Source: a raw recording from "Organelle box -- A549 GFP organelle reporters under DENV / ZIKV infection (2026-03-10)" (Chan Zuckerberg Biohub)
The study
Live A549 human lung adenocarcinoma cells, each well carrying one GFP-tagged organelle marker, were imaged in 3D every 6 h on a spinning-disk confocal. Wells were dengue-infected, Zika-infected or uninfected (two wells).

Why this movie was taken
It is one of 16 dengue fields (well C4) in a collection comparing organelle markers across conditions; it was not chosen for what it shows. Left: GFP-tagged SLC3A2, a plasma membrane marker, as a maximum projection that may not span the whole cell depth (gamma 0.7, fixed contrast; brightest parts can saturate). Right: label-free phase, one plane, of the same field. No channel reports which cells are infected. Four frames, at 0, 6, 12 and 18 h after the first; filming began a few hours after virus was added, exact delay and dose not given. 0.353 µm per pixel. Cells can move, divide or detach unseen between frames. No bleaching, drift or focus correction was added. Fields of one well may overlap and are not independent replicates.

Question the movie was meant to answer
Do the SLC3A2 signal, cell shape and cell number change over 18 h in the dengue well, and does any change differ from uninfected or Zika wells?

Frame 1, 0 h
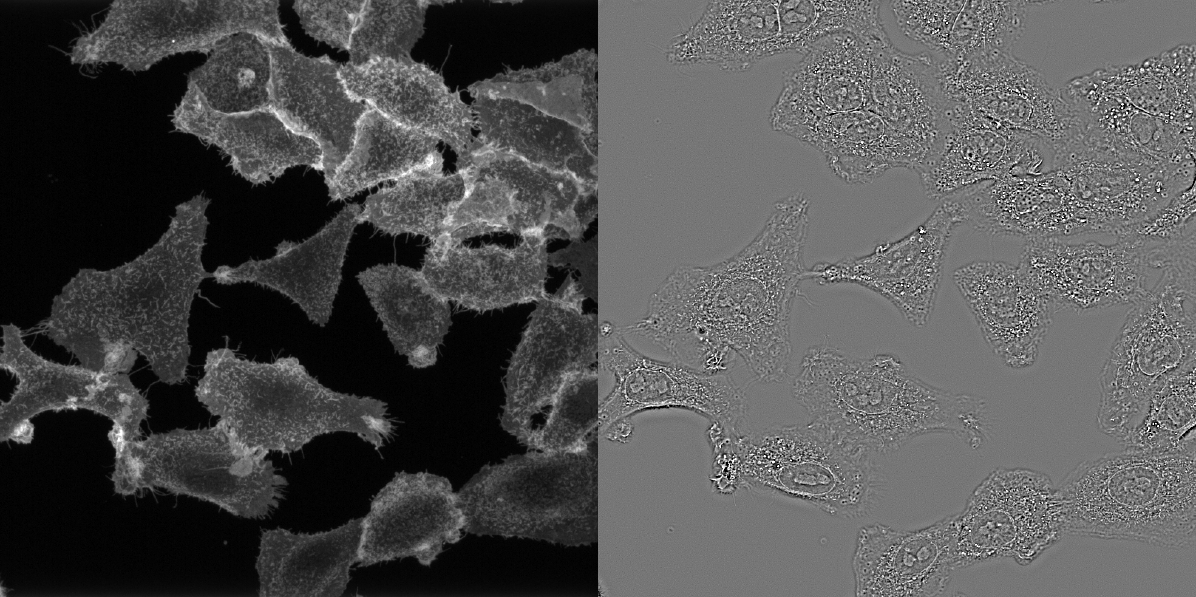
These A549 lung epithelial cells carry GFP on SLC3A2 (CD98 heavy chain), a single-pass glycoprotein known to escort amino acid transporters such as LAT1 to the cell surface and to associate with β1 integrins. SLC3A2 is made in the ER and exported through the Golgi, so its surface level depends on synthesis, secretion and endocytic turnover. Dengue virus enters by endocytosis, replicates on ER membranes and leaves by the secretory route. It could therefore alter SLC3A2 indirectly, through ER stress, altered trafficking or cell death.

A few hours after virus was added, the cells look well attached and spread, in a loose cluster with more isolated neighbours. SLC3A2 outlines short microvilli, seen as rods and dots across the cell surfaces, and fine protrusions at free edges, either filopodia or retraction fibres. Cell contacts are brighter, probably because adjoining or overlapping membranes add signal. Bright tufts at some cell tips are probably folded membrane, and one upper cell has a compact bright patch that could be a surface fold or an internal pool. Phase shows intact nuclei with nucleoli and granular cytoplasm, without widespread rounding. Brightness already varies between cells, but this cannot identify infected ones; this frame serves as the field's early reference, not an uninfected baseline.

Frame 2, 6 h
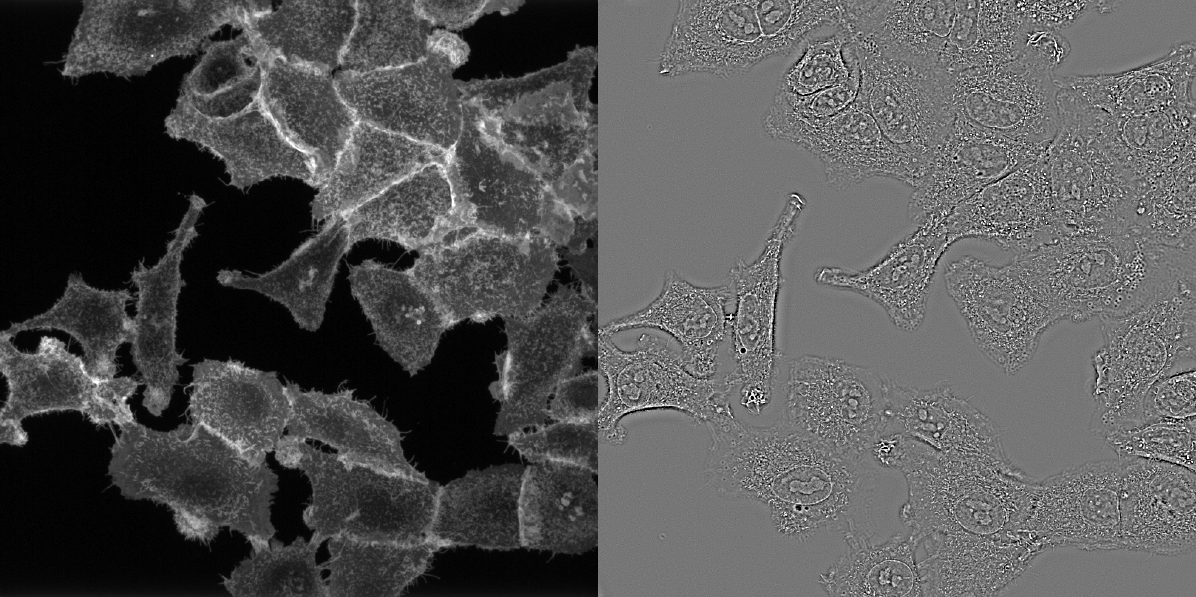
The cells stay alive, attached and motile, and several have probably divided. The broad cell among the looser ones has been replaced by a narrow spindle and a compact neighbour, each with a nucleus. A thin bridge bearing a small refractile body, probably a midbody, still joins them, so they are probably daughters. In the upper cluster, the cell that carried the bright patch has given way to two compact cells pressed together, each with a nucleus and both as faint in SLC3A2 as that cell, so these too are probably daughters not yet respread. Two cells also lie where the tailed lower cell was. By eye, visible nuclei rise from about 24 to about 30, though some cells enter across the field edge.

The upper cells have packed into a more continuous sheet, with SLC3A2 lining longer, straighter shared borders, and cells now cover about 62% of the field against 55%. Mean SLC3A2 signal over the cells is little changed (about 5% higher), so migration, growth and packing explain the brighter borders as well as a rise in the marker would.

A few cells now show central SLC3A2 patches or clustered spots, notably the triangular cell and its neighbour. These could be Golgi or endosomal pools, or surface folds, since the projection cannot separate them. Microvilli persist and no widespread rounding or cell loss appears, so there is no clear cytopathic effect yet.

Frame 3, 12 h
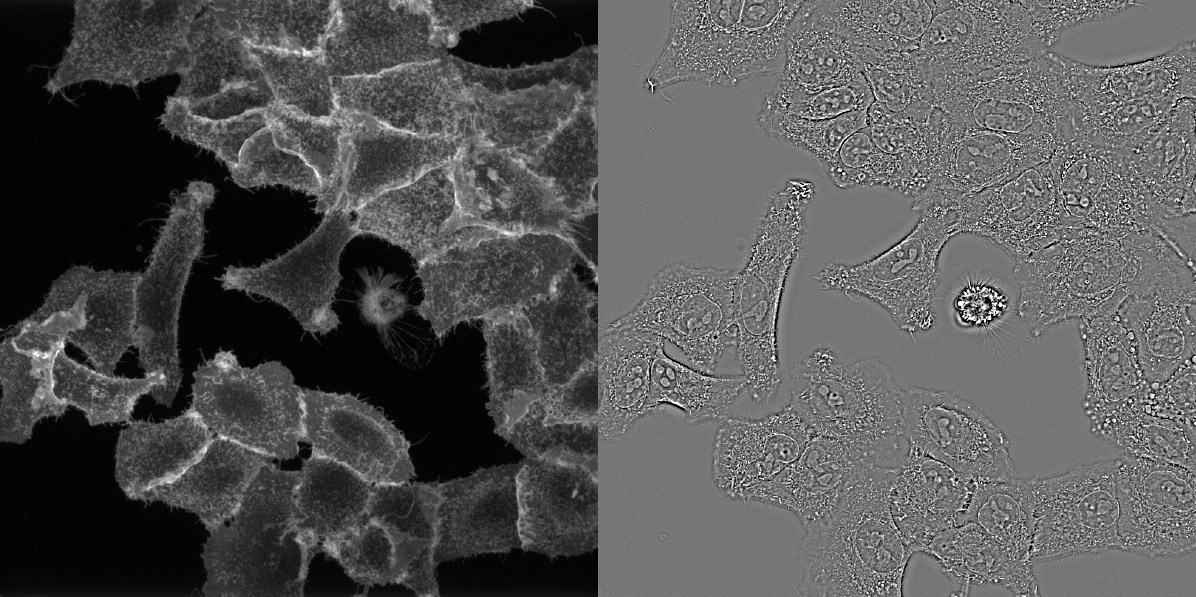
The population now shows probable growth and one clear casualty. Where the cell with clustered SLC3A2 spots lay, a cell has rounded up, leaving SLC3A2-coated retraction fibres still anchored across its old footprint. Mitotic cells also round on such fibres, but its coarse, highly refractile interior in phase favours dying over dividing. Dengue could be the cause, though uninfected cells also die and one cell cannot settle it.

In the lower group, a single broad cell has been replaced by two smaller cells, each with a nucleus, sharing a long bright border. The bright cell at the left edge has likewise become two. These are probably daughters of divisions missed between frames, and by eye about 37 nuclei are visible besides the rounded cell, so at least some cells are still cycling. The two compact upper cells have respread side by side with intact nuclei, as daughters would.

Cells at the right now carry round refractile beads. SLC3A2 outlines many as small rings and some bulge from the free edge, so they are probably blebs of the plasma membrane rather than lipid droplets, and possibly a sign of stress.

The triangular cell has lost its central patch, so that structure was transient, while a cell in the upper sheet now shows irregular bright patches over its centre. Microvilli and bright contacts persist, without general loss of surface SLC3A2.

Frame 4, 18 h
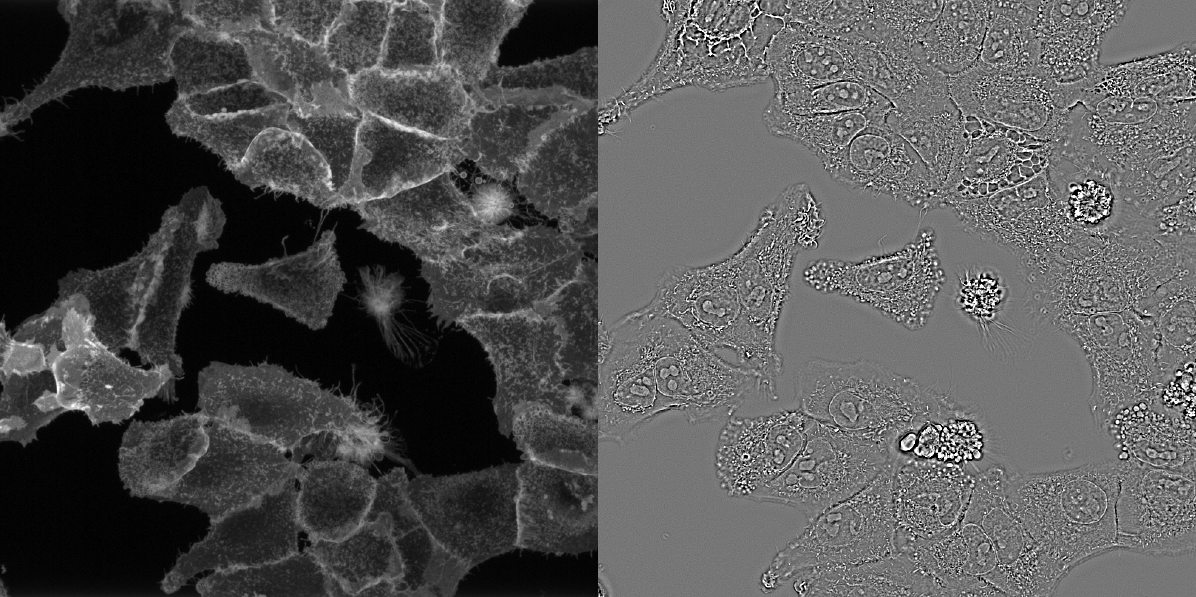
Cell death is now spreading, though most cells keep nuclei, microvilli and joined borders. The first rounded cell is still refractile on the same SLC3A2-coated retraction fibres after 6 h, too long for ordinary mitosis, so dying is now the stronger reading. About three more shrunken, refractile cells have appeared. One, broken into several rounded bodies, lies where the cell beside the tailed cell's old position was at 12 h; both probable daughters in the lower group remain. Another is at the right edge, among cells that were blebbing at 12 h. The third, in the upper sheet, lies where the cell with irregular SLC3A2 patches was, with small SLC3A2-lined rings beside it, probably shed vesicles or blebs.

The triangular cell has pulled off the sheet, trailing thin membrane threads, and SLC3A2-lined beads have largely replaced its microvilli, probably blebs as its cortex weakens. Similar beads line a cell at the right and one of the lower probable daughters, so blebbing now reaches cells that still have clear nuclei. Two upper cells show a coarse phase network, probably vacuolation, with no matching network in SLC3A2.

Mean SLC3A2 signal over the cells falls by about 10% in these 6 h, even leaving out the refractile areas. The left cluster instead brightens, perhaps through overlap or folding. Surface marker is therefore reduced modestly rather than lost.

Dengue can kill A549 cells by apoptosis, but no marker here shows which of these cells are infected.

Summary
SLC3A2 escorts amino acid transporters to the plasma membrane and binds β1 integrins (PMC9418156, PMC3879186). Dengue could alter it indirectly, because the virus replicates on ER membranes and uses the secretory route that delivers SLC3A2.

At 0 h the cells were spread, with SLC3A2 on microvilli, edge fibres and contacts. By 6 h the upper cells had packed into a more continuous sheet and several cells had probably divided, one pair still joined by a probable midbody. More probable daughters appeared by 12 h, when one cell had rounded on SLC3A2-coated fibres and others had begun to bleb. By 18 h the rounded cell was still refractile, about three others had joined it, blebbing had reached the triangular cell and others, and two cells showed a coarse phase network. Most cells still looked viable.

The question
SLC3A2 changes modestly in this field: its mean signal over the cells rose about 5% by 6 h, then fell to about 11% below the start by 18 h, while microvilli and bright borders persisted. A second field of the dengue well fell about 16% over 18 h. Three uninfected fields, from two wells, rose 11–19%, and one Zika field rose about 3%. Bleaching alone does not explain the fall, because the uninfected fields brightened. The direction therefore differs in dengue, but with one dengue and one Zika well, few fields and different starting densities this is a lead, not proof.

Cell shape changes late. Refractile area, which pools dying, blebbing and vacuolated cells, grew from under 0.1% of the field to about 2.5–2.8% in both dengue fields and from 0.6% to 2.1% in the Zika field. It stayed near its start, at about 1% or less, in the uninfected fields. The change therefore accompanies infection but is not clearly specific to dengue.

Cell number in this field rises and then stalls: by eye, about 24, 30, 37 and 35 nuclei in living cells, plus one dying cell at 12 h and four at 18 h. Migration across the edge makes this approximate. Cells covered 1.2–1.3 times more area over 18 h in the dengue and Zika fields, against 1.5–1.7 times in the uninfected ones. Coverage is not a cell count, and the uninfected fields mostly began sparser. No infected cell is identified, so attributing any death to dengue needs a viral label.

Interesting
1. Retraction fibres outlast rounding. The first dying cell kept SLC3A2-coated fibres for at least 6 h, with a tuft on one side and a fan on the other at both times, so its anchors seem to release slowly. In an uninfected field, a cell rounded on fibres at 12 h without the coarse interior, and spread cells lay there by 18 h, as after mitosis. The persistence is clear; the mechanism is a guess. Image β1 integrin, paxillin and a caspase reporter every few minutes.

2. Two sheet cells developed a coarse phase network by 18 h without a matching SLC3A2 network, and at least three cells in another dengue field became vacuolated. None comparable was seen in the three uninfected fields at 18 h. Vacuoles not lined by much SLC3A2 fit swollen ER or endosomes; Zika is known to cause ER-derived vacuoles (PMC6971992). Confidence is good for vacuolation and low for its origin. Test with ER and endosome markers, fluid-phase dextran and dengue NS3 staining.

3. Blebbing and central SLC3A2 patches may precede death. A dying cell appeared at 18 h among cells blebbing at 12 h, and two others lay where patched cells had been one frame earlier. Patches alone do not predict death: one patched cell in another dengue field survived all 18 h, and patches also occur in uninfected cells. Confidence is low, since identity was not tracked. Follow single cells with Golgi and endosome markers, annexin V and a viral reporter, in infected and uninfected wells.

